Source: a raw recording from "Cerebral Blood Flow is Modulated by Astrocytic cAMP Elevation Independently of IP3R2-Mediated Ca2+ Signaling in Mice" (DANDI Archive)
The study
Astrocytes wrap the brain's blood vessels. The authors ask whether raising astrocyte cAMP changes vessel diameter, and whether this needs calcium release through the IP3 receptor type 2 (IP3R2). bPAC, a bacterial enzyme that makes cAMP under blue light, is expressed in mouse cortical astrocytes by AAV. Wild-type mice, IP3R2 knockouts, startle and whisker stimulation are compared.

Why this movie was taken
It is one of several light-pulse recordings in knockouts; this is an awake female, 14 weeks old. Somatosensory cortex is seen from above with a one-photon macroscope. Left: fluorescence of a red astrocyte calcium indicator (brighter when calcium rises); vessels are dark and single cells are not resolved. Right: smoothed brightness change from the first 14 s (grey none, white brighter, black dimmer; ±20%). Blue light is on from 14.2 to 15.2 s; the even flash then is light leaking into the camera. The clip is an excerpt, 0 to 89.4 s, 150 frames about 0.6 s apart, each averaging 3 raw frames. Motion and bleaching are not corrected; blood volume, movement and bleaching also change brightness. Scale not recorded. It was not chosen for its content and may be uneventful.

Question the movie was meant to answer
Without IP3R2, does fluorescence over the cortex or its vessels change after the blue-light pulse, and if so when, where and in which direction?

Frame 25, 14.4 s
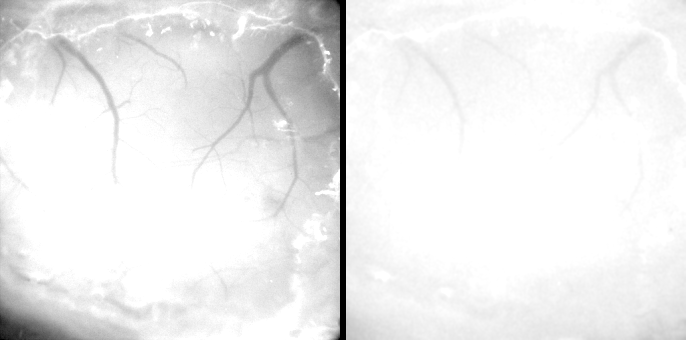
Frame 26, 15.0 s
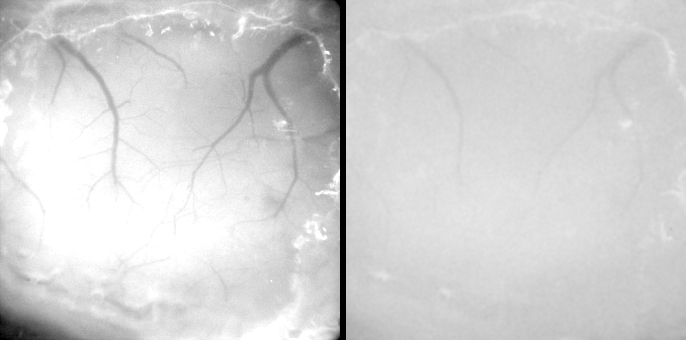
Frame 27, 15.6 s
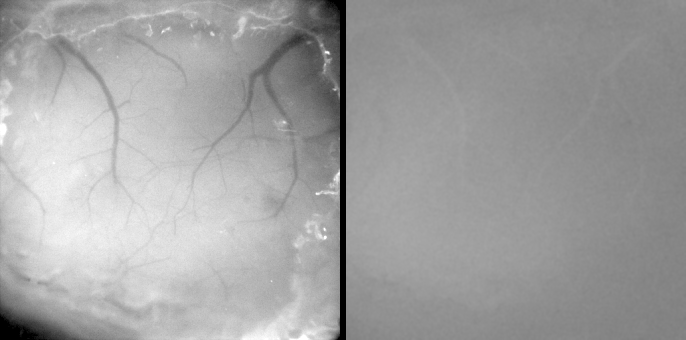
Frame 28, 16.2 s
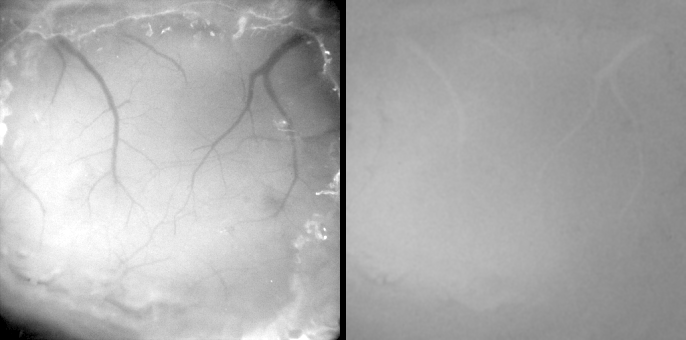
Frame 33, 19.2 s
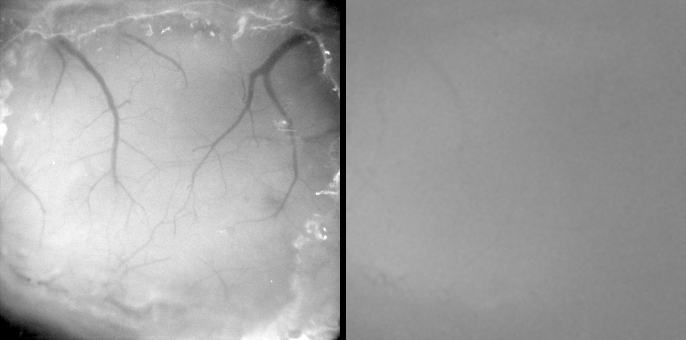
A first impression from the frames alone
Broad brightening that keeps growing in the dark after the blue pulse, in a mouse lacking IP3R2. Seen: after the leaked light has gone, tissue brightness rises from about 4% at 15.6 s to a peak of about 7% near 16.8 s (10% in the lower left), and is half gone by 19.2 s. The largest later spontaneous tissue swing is about 3%. Growth after light-off rules out leakage as the only cause and argues against a fast-decaying light effect on the indicator. The rise is confined to cortex: at 16.2 to 20.4 s it ends along a wavy border at the lower window margin, where bone or scar does not brighten. Known: IP3R2 carries most large somatic astrocyte calcium release. Inference: cAMP could recruit calcium entry or another store channel without IP3R2. A flash-evoked arousal response, or a brief loss of absorbing blood, could produce the same signal in one trial.

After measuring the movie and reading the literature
Astrocyte signal rises after light without IP3R2
In one awake mouse lacking the main astrocyte calcium-release channel, a calcium dye's brightness over the cortex kept rising for over a second after a one-second blue flash had ended; all four other light-pulse recordings also brightened, but with no enzyme-free control the cause (cAMP, seeing the flash, blood or the dye itself) is untested.

The tests that would decide the cause cannot be run: there is no light movie without bPAC, no calcium-insensitive red label and no blood channel. What follows is the signal, then its likely nature.

The brightening is real. In this knockout the lower-left cortex reads 5.6% at 15.6 s, with the blue light off, and 10.0% at 16.8 s, then fades. Subtracting the weakly responding right edge leaves a 7.7% transient, gone by 24.6 s. Its growth of 3.4 points exceeds all later growth in the movie (maximum 1.99). 

All 5 light-pulse movies brighten after the pulse: 4 from 3 knockouts, 1 wild type. Growth beyond later spontaneous growth is found in 4 of 5, narrowly in the wild type and not in knockout 086.

Processing could not easily make it. Leak only adds light, and three-frame averaging would make leak fall from 15.6 s, not rise. The 89 s excerpt limits the spontaneous comparison. The percentage panel exaggerates nothing here: raw brightness gives the same values. The first reader's claim that bone stays dark is wrong; margins rise about 4%.

Is it calcium? In the main movie the growing part shows no vessel signature, unlike spontaneous swings, so large-vessel blood is unlikely to drive it. But vessels are briefly brighter there at 15.6-16.2 s, and in the other four movies the growth does carry a vessel signature that could account for 0.41 to all of it. The repeats therefore support the brightening more than they support calcium.

Photoactivation of a red indicator is known (PMC3586699; PMC13167472). With R-GECO1's decay, at most 0.41 of the 15.6 s value should remain at 16.8 s; 1.79 is seen. It may make the first step, and the indicator here is unnamed.

If calcium, its trigger is unknown. bPAC is fast and lasting enough (PMC8522238). Yet these mice are awake; the nearest paper I opened shows bPAC-free mice dilating vessels to such light (PMC10487464), and some behaviour-linked astrocyte calcium survives IP3R2 loss (PMC12293227). The same mouse's startle session shows nothing above 0.7%, weak evidence because timing and state are not stored.

The source paper (PMC12260423) could not be opened; this recording belongs to its stated test, so the trace is probably there. The deciding control is the same hidden flash in mice with indicator but no bPAC.

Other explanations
1. Seeing the flash, arousal, then IP3R2-independent astrocyte calcium: about 0.25. For: awake, variable latency; same group's bPAC-free mice dilate arterioles to cortical LED (PMC10487464); some behaviour-linked astrocyte calcium survives in Itpr2 knockouts (PMC12293227). Against, weakly: lower-left focus; no event above 0.7% in the startle session, where 1.8 s bins of 112 would show 9.7%.
2. Blue-light photoactivation of the red indicator: about 0.25 as main cause, likelier for the first step. For: R-GECO1 (PMC3586699) and jRGECO1a (PMC13167472) do this; maps are alike across mice (r 0.80-1.00), and in 112 step and growth maps match (r 0.96). Against: R-GECO1's half-life of 0.56-0.94 s predicts at most 0.41 of the 15.6 s value by 16.8 s; seen 1.79 in 112 and 0.89-1.71 in the others. Indicator here unnamed; another could be slower.
3. Blood or vessel change: about 0.15 as main cause in 112, more elsewhere. For: spontaneous maps resemble growth (r 0.88 in 112); the vessel index scaled by spontaneous swings could account for 0.41 (113), 0.63 (109), 0.66 (071) and all (1.87, 086) of the growth; in 112 the vessel index itself is raised at 15.6-16.2 s (0.43, 0.59; pre-pulse mean 0; later mean 0.34, SD 0.24). Against: in 112 that share is -0.26, and averaged over 16.2-18.0 s vessels do not stand out in any movie (ratio -0.07 to 0.04 against 0.13-0.27). Capillary blood is not excluded.
4. Leak, motion, saturation, processing: under 0.05.

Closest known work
Nearest opened: PMC10487464 (passages): same group, cortical blue LED in awake mice; bPAC-free controls dilate vessels. Differs: Gq tool, plasma label, no awake astrocyte calcium, no knockout. Left as new: a post-flash rise of an astrocyte calcium indicator in IP3R2 knockouts, unless the unread source paper shows it. 
PMC12293227 (passages): residual behaviour-linked astrocyte calcium in Itpr2 knockouts; no cAMP tool. 
PMC12554215 (passages): astrocyte cyclase potentiation persists in IP3R2 knockouts; no knockout calcium rise in the passages. 
PMC3586699, PMC13167472 (passages): blue-light artefacts of red indicators. 
PMC8522238 (passages): bPAC kinetics in neurons. 
PMC6981284 (passages; startle from its abstract): air-puff astrocyte calcium; knockouts not found in the passages. 
PMC12260423: source, not readable.

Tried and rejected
Leak as sole cause (light off, growth, hot spot x 52 against 121). Motion (0.09 px at most). No response outside cortex (margins rise 4%). Large-vessel blood as main source in 112 (growth vessel index -0.16); the index's positive control is its correlation with later spontaneous swings, r 0.37-0.70. It could not be rejected for growth in the other four movies. The startle session as a decisive arousal control (times, state unknown, detrended). Map shape cannot separate photoswitching from calcium. My earlier broad statement that vessels never stand out was too wide and is withdrawn.

